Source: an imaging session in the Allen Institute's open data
# A late 4 Hz echo in the inhibitory cells of an idle visual cortex

When the picture in front of this mouse changed, the inhibitory neurons of its visual cortex often answered twice. The first answer came within a tenth of a second. Then, on about half the occasions when the mouse sat still, the network paused and rang: about three waves at nearly 4 Hz, centred a second and a half after the change, with nothing new on the screen. For one group of cells, commonest in layer 1, this echo, when it came, was more than twice the size of the response to the picture itself.

The echo was easy to see because the mouse was a beginner that let nearly every change pass and sat for 51 minutes. Then it began to run. The ringing stopped, and the same changes now pushed more than half of the inhibitory cells down for several seconds. All measurements below come from this one hour in one animal.

## The circuit and the experiment

Inhibitory neurons control when, and how strongly, the excitatory cells of the cortex can fire. Parvalbumin cells mainly inhibit cell bodies, somatostatin cells inhibit dendrites, and VIP cells inhibit other inhibitory cells. Neurogliaform cells, common in layer 1, spread a slow inhibition over the dendritic tips near the surface. In this four-month-old male mouse from the Allen Institute, inhibitory neurons of all classes were targeted with the calcium indicator jGCaMP8s. The recording does not say which cell belongs to which class, so every such assignment below is a guess.

Eight planes in primary visual cortex, each 400 µm wide and from 36 to 312 µm deep, were imaged about 11 times a second. They gave 383 cells, after leaving out noisy cells, possible duplicates between planes and cells at the image edge. Activity is given as ΔF/F, the percentage rise in fluorescence above baseline, or in standard deviations (SD) of a cell's own fluctuations. The mesh of inhibitory axons and dendrites between the cell bodies, the neuropil, gave a pooled signal of the whole inhibitory network.

The task was the first stage of learning to detect a change. A stationary grating stayed on the screen, typically for 9 s, and then turned by a right angle with no blank in between. There were four gratings, labelled 0°, 90°, 180° and 270°. A lick within a second of a change earned water. The mouse licked in time for 19 of 321 changes (6%), close to the 4% expected from its licking at other moments. Another 29 changes came with free water.

The first response was conventional. With the mouse motionless, a change excited 70% of the cells (about half if the surrounding neuropil signal is subtracted in full) and suppressed 5%. The population signal peaked at 7.5% ΔF/F after 0.23 s and was mostly gone within a second.

## The resting network rings in short bursts

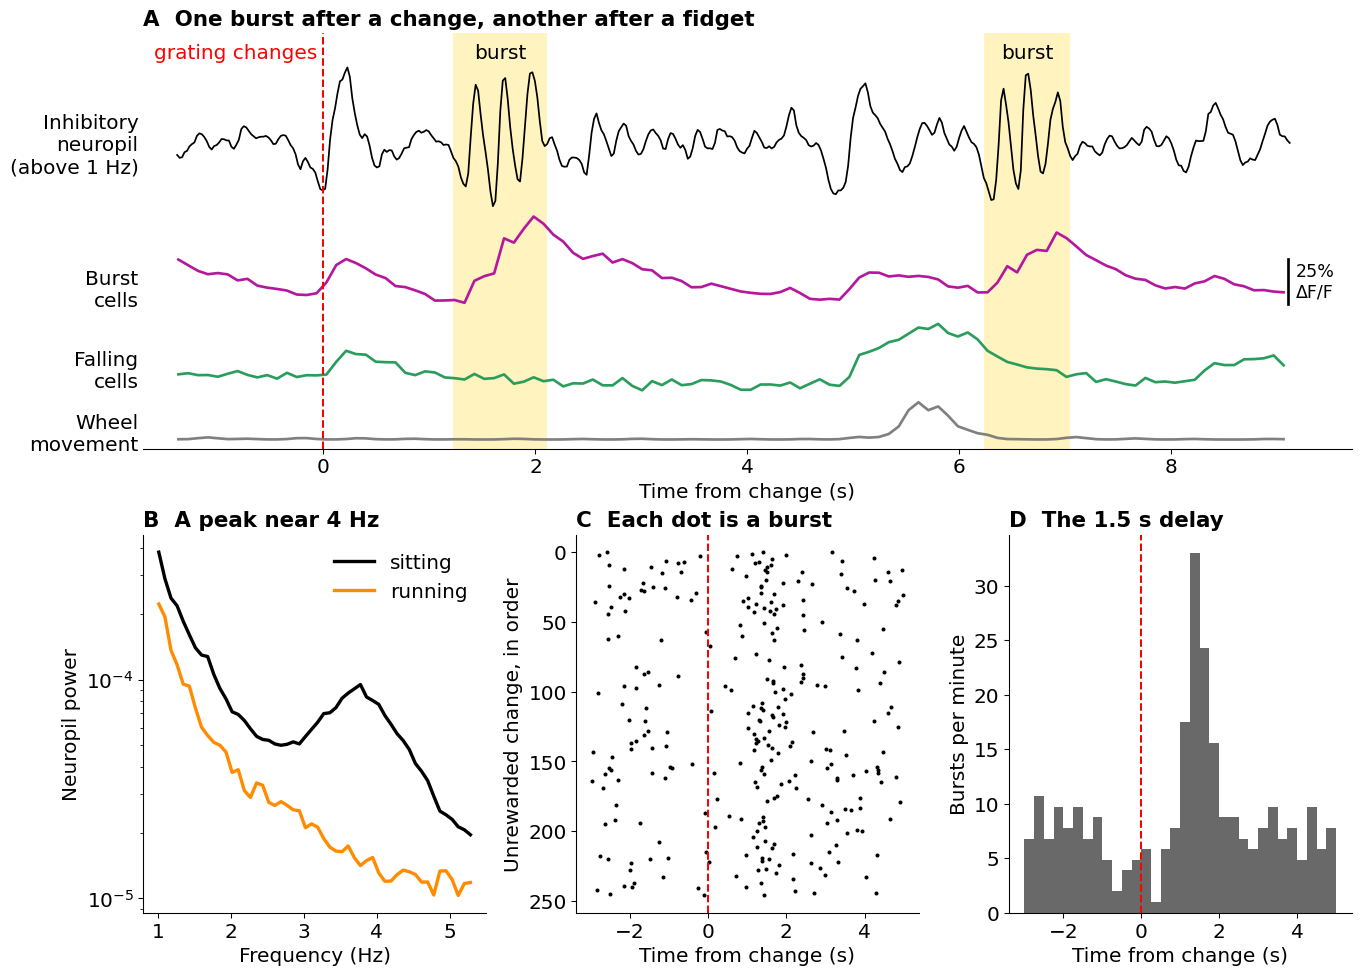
The inhibitory neuropil produced 414 bursts of oscillation during the hour (panel A shows two). Their frequency was 3.8 Hz (panel B), and a typical burst lasted 0.8 s. They came 11 times a minute while the mouse was still, filling 14% of that time, and once or twice a minute while it fidgeted or licked. None occurred in almost nine minutes of running. Bursts also kept their distance from each other. Only 9% followed the previous one within 2.5 s, against 23% for equally long events scattered through the still periods, though the gap narrowed when fainter bursts were counted.

The whole imaged column took part. The waves were nearly synchronous from layer 1 to the deepest plane, and 71% of the cell bodies followed them in phase even after the surrounding neuropil signal was subtracted in full. A shaking brain is an unlikely source, since the waves were strongest when the animal was stillest and brightened nearly all the affected cells together. Nor were they a faster rhythm, such as licking or heartbeat, disguised by slow imaging. The planes were scanned at staggered moments, and the wave advanced between them as a true 3.8 Hz wave should.

Electrical recordings have described a 3–6 Hz rhythm in the visual cortex of quiet mice. It is blocked by movement, is strongest in the thalamic input layer, and may be the mouse's counterpart of the human alpha rhythm (Senzai and colleagues, Neuron, 2019). The bursts here are very probably that rhythm, which is thought to arise in the loop between thalamus and cortex when arousing inputs such as acetylcholine are weak.

## A change of picture sets off a burst 1.5 seconds later

Of 247 unrewarded changes during the sitting period, 40% were followed by a burst 1 to 2.2 s later (panels C and D above). The same window caught a burst 16% of the time when the change times were shifted at random, and after 4 of 39 sham changes that left the picture as it was. When the mouse stayed motionless throughout, the figure rose to 51%, against 15% for equally motionless moments without a change.

The delay was fairly stereotyped. Bursts peaked at a median of 1.5 s, with the middle half between 1.2 and 1.8 s. The size of the first response said little about whether an echo would come: it averaged 6.7% ΔF/F before a burst and 6.3% otherwise. What the animal did mattered greatly. Only 1 of 43 rewarded changes, which set the sitting mouse licking and shifting, had a burst in that window.

Vision was not the only trigger. When a fidget ended, a burst followed 0.2 to 1.4 s later in 39% of cases, compared with about 17% in equally long windows at other still moments. The common cause may be a surge of activity that then subsides.

In other work the rhythm often follows the disappearance of a stimulus (Senzai and colleagues, 2019). Here the screen never went blank, so the fading of the onset response may be enough. A plausible mechanism is that thalamic cells hyperpolarise as their drive falls away, and after about a second begin to fire rhythmic rebound bursts. Movement would keep them depolarised and prevent this. Familiar stimuli can also induce oscillations near 5 Hz (Gao and colleagues, Journal of Neuroscience, 2021), but one session cannot say whether experience contributed.

## Bursts favour the inhibitory cells of layer 1

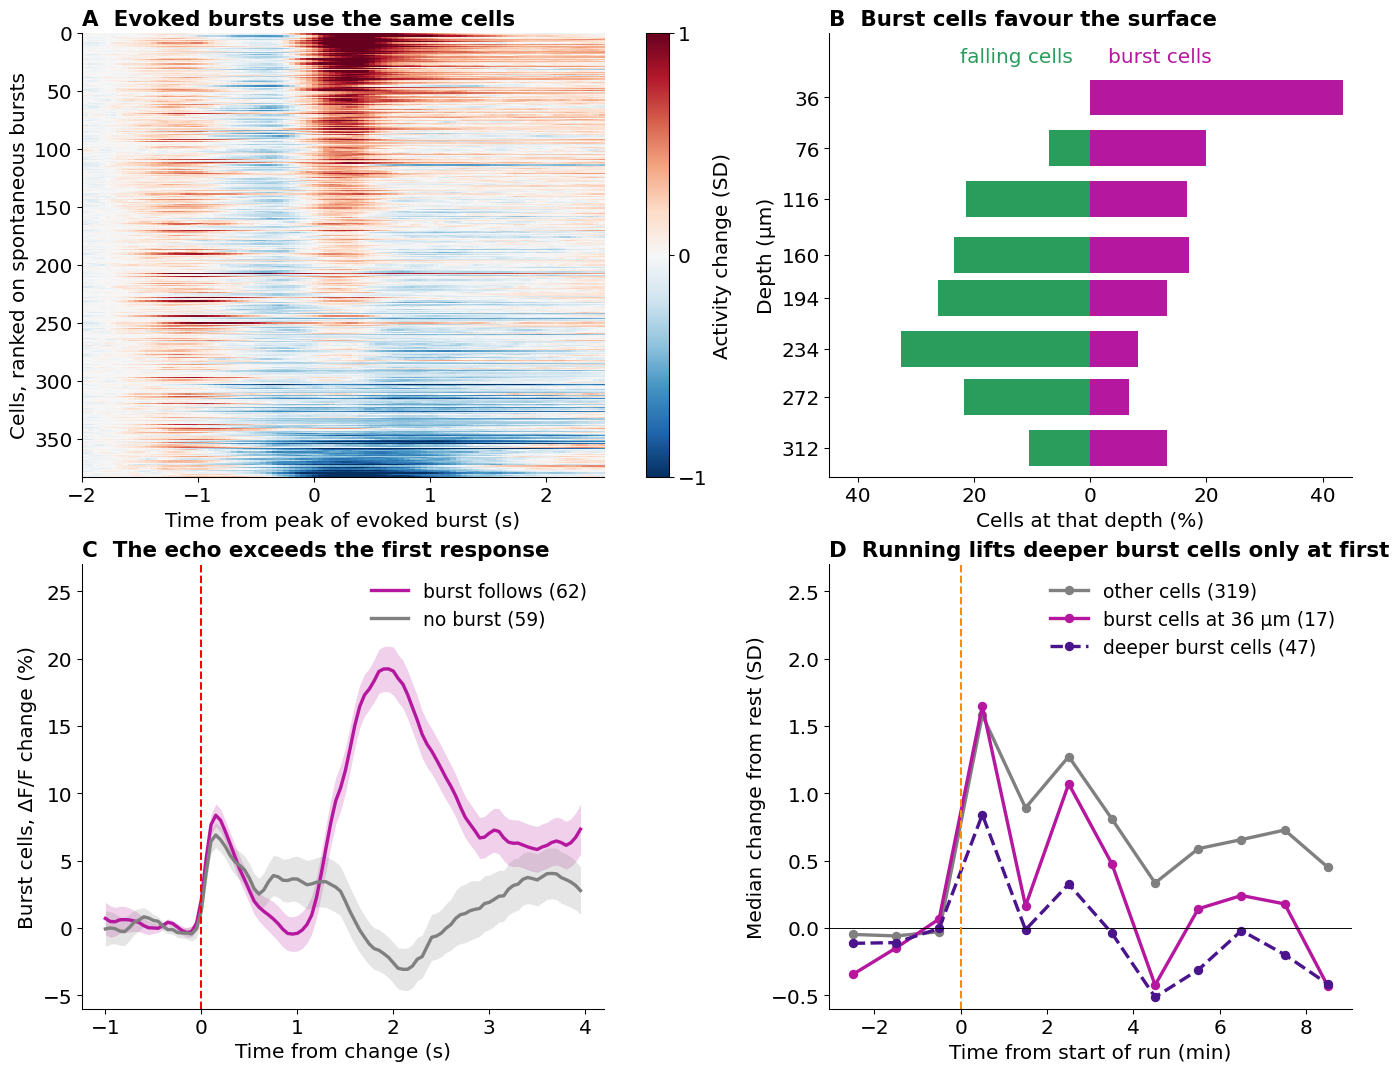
Although most cells followed the individual waves, they differed sharply in whether a burst raised or lowered their overall activity. Sixty-four cells (17%) rose by more than half an SD from their level just before the burst, a median of 15% ΔF/F. These are the "burst cells" of the figures. Another 68 (18%), the "falling cells", dropped by a median of 10%, and their drop was present in the uncorrected fluorescence too. The two groups are the ends of a continuum, but each cell kept its place on it. Responses to 219 spontaneous bursts predicted responses to 98 evoked ones with a correlation of 0.96 across cells (panel A).

Depth mattered (panel B). At 36 µm, within layer 1, 44% of the cells were burst cells and none of the 39 was a falling cell. At 234–312 µm, 9% were burst cells and 22% were falling cells.

For the burst cells, the echo outweighed the first response (panel C). They rose by 7% ΔF/F at the change itself and by 17% about two seconds later if a burst came. Without a burst the second peak was absent. The falling cells depended less on the rhythm. They dipped by 13% after changes with a burst but also by 10% after changes without one. In spontaneous bursts they fell by 13% if the mouse had just moved and by only 5% if it had not. Much of their dip may therefore belong to the lull that permits a burst.

Running lifted the burst cells mainly at first (panel D). In the first minute of the long run their median rise was 1.1 SD, against 1.6 SD for all other cells. Over the whole run it was only 0.1 SD, against 0.8 SD. This contrast came from the deeper burst cells. Those at 36 µm gained about as much as their neighbours in that plane.

Work that matched activity to gene expression found that one neurogliaform subtype, along with parvalbumin basket cells and a few other types, is most active in synchronised, resting states (Bugeon and colleagues, Nature, 2022). A reasonable guess is that some superficial burst cells are of that neurogliaform kind and the deeper ones are basket cells. If so, each burst would leave a slow inhibition on the dendrites where feedback from other areas arrives.

## Deeper cells hold the picture for as long as it stays

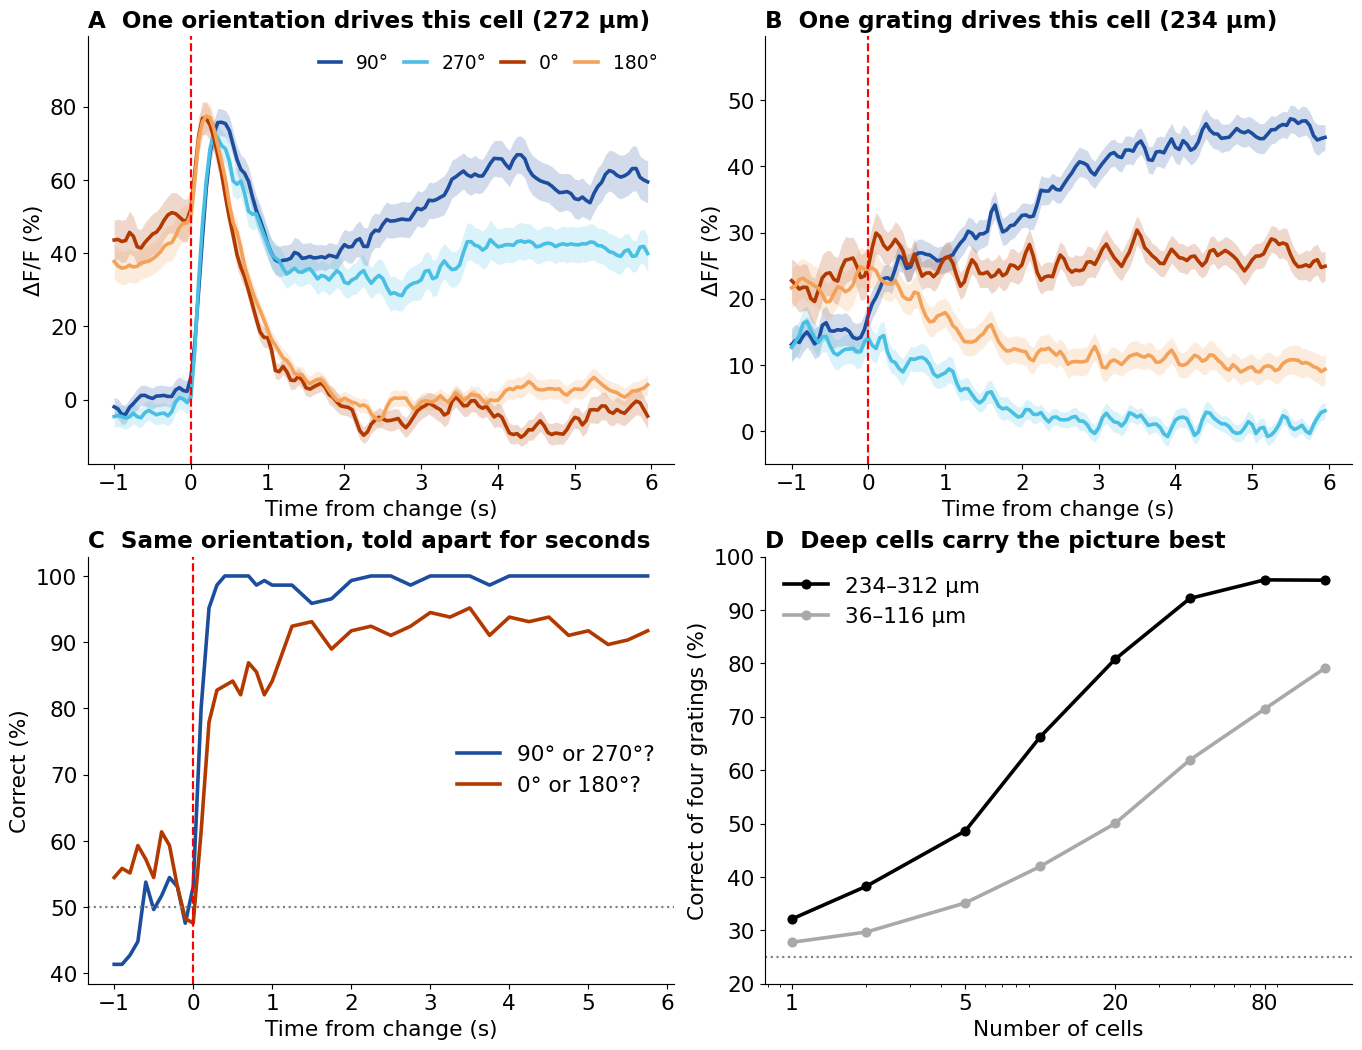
Beneath these swings, the cells kept a steady record of what was on the screen. On held-out trials, the population identified which of the four gratings was present 88% of the time in the first half second, and 96% of the time after 5 s. Accuracy was still 97% for the 38 gratings that could be tested at 15 s. It was 96% in the middle of a burst, although the slow calcium signal could bridge a short interruption.

The cells reported more than orientation. The 90° and 270° gratings have the same orientation and presumably differ in where their light and dark bars fall. Some cells treated them much alike (panel A), while others drew them apart over several seconds (panel B). The population separated this pair without error and separated 0° from 180° 92% of the time (panel C). The preference was lopsided: 166 cells were more active under 90° and only 37 under 270°, although the mouse moved about equally under both. The bias grew from one corner of the field to the opposite one, in roughly the same direction in all eight planes.

Inhibitory cells are generally thought to pool the activity of their excitatory neighbours. Such pooling blurs orientation in mice, where neighbours prefer different angles, but preserves position, which neighbours share. The likely explanation is that this small patch of cortex looks at only a bar or an edge of the grating, and its inhibition follows what lies there.

The record was mostly kept at depth (panel D). Twenty randomly chosen cells from 234–312 µm identified the grating 81% of the time, and forty reached 92%. The same numbers of cells from 36–116 µm managed 50% and 62%. Of the 52 most selective cells, 39 lay in the three deepest planes, nearest the thalamic input.

During running the cells told the gratings apart as well as ever, but two gratings traded places. A readout learned while the mouse sat scored only 55% once it ran. It still named 90° and 270° on all 28 occasions, yet it swapped 0° and 180° on 25 of 27. The swap began with the run, and a drifting focus would hardly reverse one pair while sparing the other. The best guess is a shift of gaze. Moving the eyes by about one bar's width would exchange light and dark for one orientation, while merely sliding along the bars of the other.

## The first response does not wear out

Repetition had little effect. The response to a change averaged 6.2%, 6.7% and 6.7% ΔF/F in successive thirds of the sitting period. The echo followed 57%, 49% and 47% of motionless changes in the same thirds, a decline too small to trust with about 40 changes in each.

Nor did it clearly matter how long the old grating had stood. Changes drew 7.1% ΔF/F after more than 12 s and 6.2% after less than 8 s, a difference within the scatter between trials. Perhaps the inputs that carry the response recover within the five seconds or more that always separated changes.

Bursts are reported to weaken the visual responses of excitatory cells (reviewed by Senzai and colleagues, 2019). The inhibitory cells here showed no reliable weakening, but only 16 suitable changes arrived just after a burst.

## During running, a change suppresses inhibitory cells for seconds

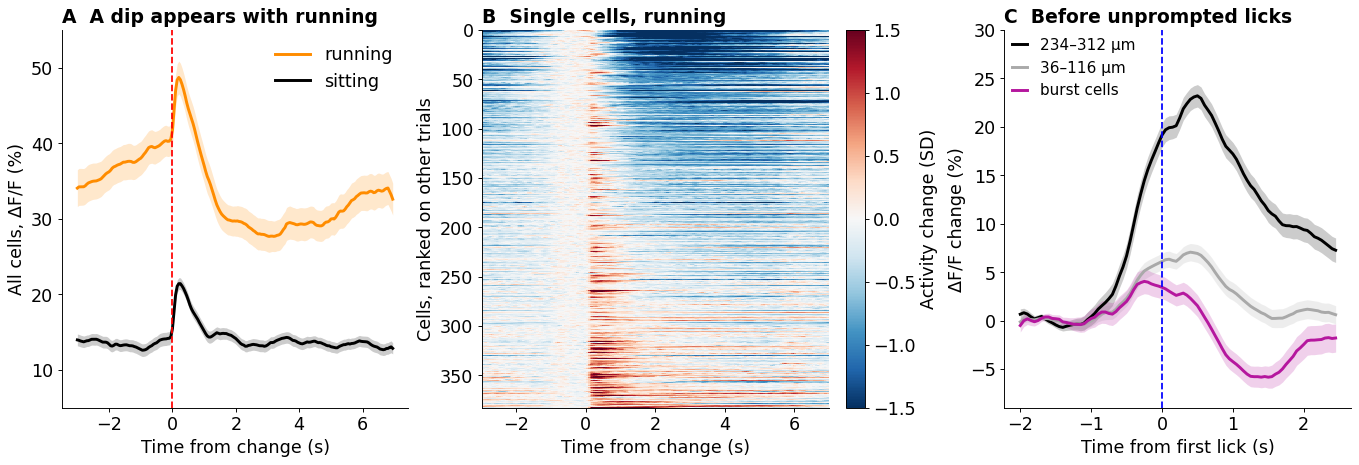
In the 51st minute the mouse set off at about 18 cm/s, and it ran for 90% of the remaining time. Mean activity rose from 10% ΔF/F in the preceding still periods to 35%. Nearly two thirds of the cells rose by more than half an SD.

The first response to a change hardly grew: 6.9% ΔF/F while running and 6.4% while still. What followed was different (panel A). Across 50 unrewarded changes, mean activity fell from 40% beforehand to 29% at 1.5–3 s. In all, 217 cells (57%) were suppressed and 28 were excited (panel B). While the mouse sat, 75 cells fell and 123 rose in that window, leaving the mean unchanged. The hundred most affected cells, chosen on separate trials, dropped from 60% to 32% and had recovered only to 51% after seven seconds. Their activity formed a sawtooth, climbing while the picture stood and collapsing when it changed.

The mouse slowed by only about 1 cm/s after a change, and the size of the dip was unrelated to the slowing. The dip appeared with all four gratings, and slow drift cannot produce something locked to each change. It involved 69% of the cells in the top three planes and about 40% of those at 194–272 µm, though it was common again in the deepest plane.

VIP cells are known to be driven by running and suppressed by high-contrast gratings (Millman and colleagues, eLife, 2020). In trained mice they ramp up between familiar images and fall when one appears (Garrett and colleagues, eLife, 2020). Here a similar pattern, stretched over many seconds, appeared in a mouse that was not doing the task, and probably in too many cells for all to be VIP cells. It therefore need not reflect a learned expectation. One guess is that a fresh grating recruits somatostatin cells, which inhibit other inhibitory cells and gradually let go as their input adapts. In that case the excitatory cells need not be released from inhibition at all. Running may simply lift the target cells high enough for this suppression to show.

## Cells rise before a lick, but so does the body

The mouse began 110 bouts of licking well away from any change. In the half second before the tongue reached the spout, 85% of the cells increased their activity. The rise began about 0.6 s before the lick and was roughly three times larger in deep cells than in superficial ones (panel C above). Averaged over all cells it reached 11% ΔF/F by the first lick and peaked at 13% half a second later, nearly twice the response to a new grating. Burst cells rose only briefly and then fell below baseline.

This is probably not a signal specific to licking. The wheel began to stir at almost the same moment, and fidgets without licks engaged the same cells (correlation 0.91). Ten cells distinguished an imminent lick from other moments 70% of the time and all the cells 80%, but the wheel alone achieved 83%. A second or more ahead, the cells were near chance. The likely source is a general movement or arousal input, perhaps joined by eye movements that sweep the grating across the retina.

The 19 successful trials did have a larger early response than the ignored changes, 11% against 7% ΔF/F. The rise that precedes an unprompted lick would account for about four fifths of the difference, so it may be this same movement signal.

## What the hour shows

The mouse's failure was not for lack of information in the visual cortex, since a few dozen inhibitory cells could name the grating long after it appeared. The size of the first response to a change was also much the same all hour. The seconds that followed depended on the animal's state. At rest, a change often released a delayed rhythm that favoured the cells of layer 1. During running, it set off a long fall in the activity of inhibitory cells.

The run came once and late, so it is entangled with time and thirst, and the focus drifted by 8–14 µm over the hour. Pupil size and eye position were not available. Whether the echo fades as the mouse learns the task remains open. This session suggests that it should become rarer for a simple reason: a mouse that answers a change by licking no longer stays still long enough for its cortex to ring.

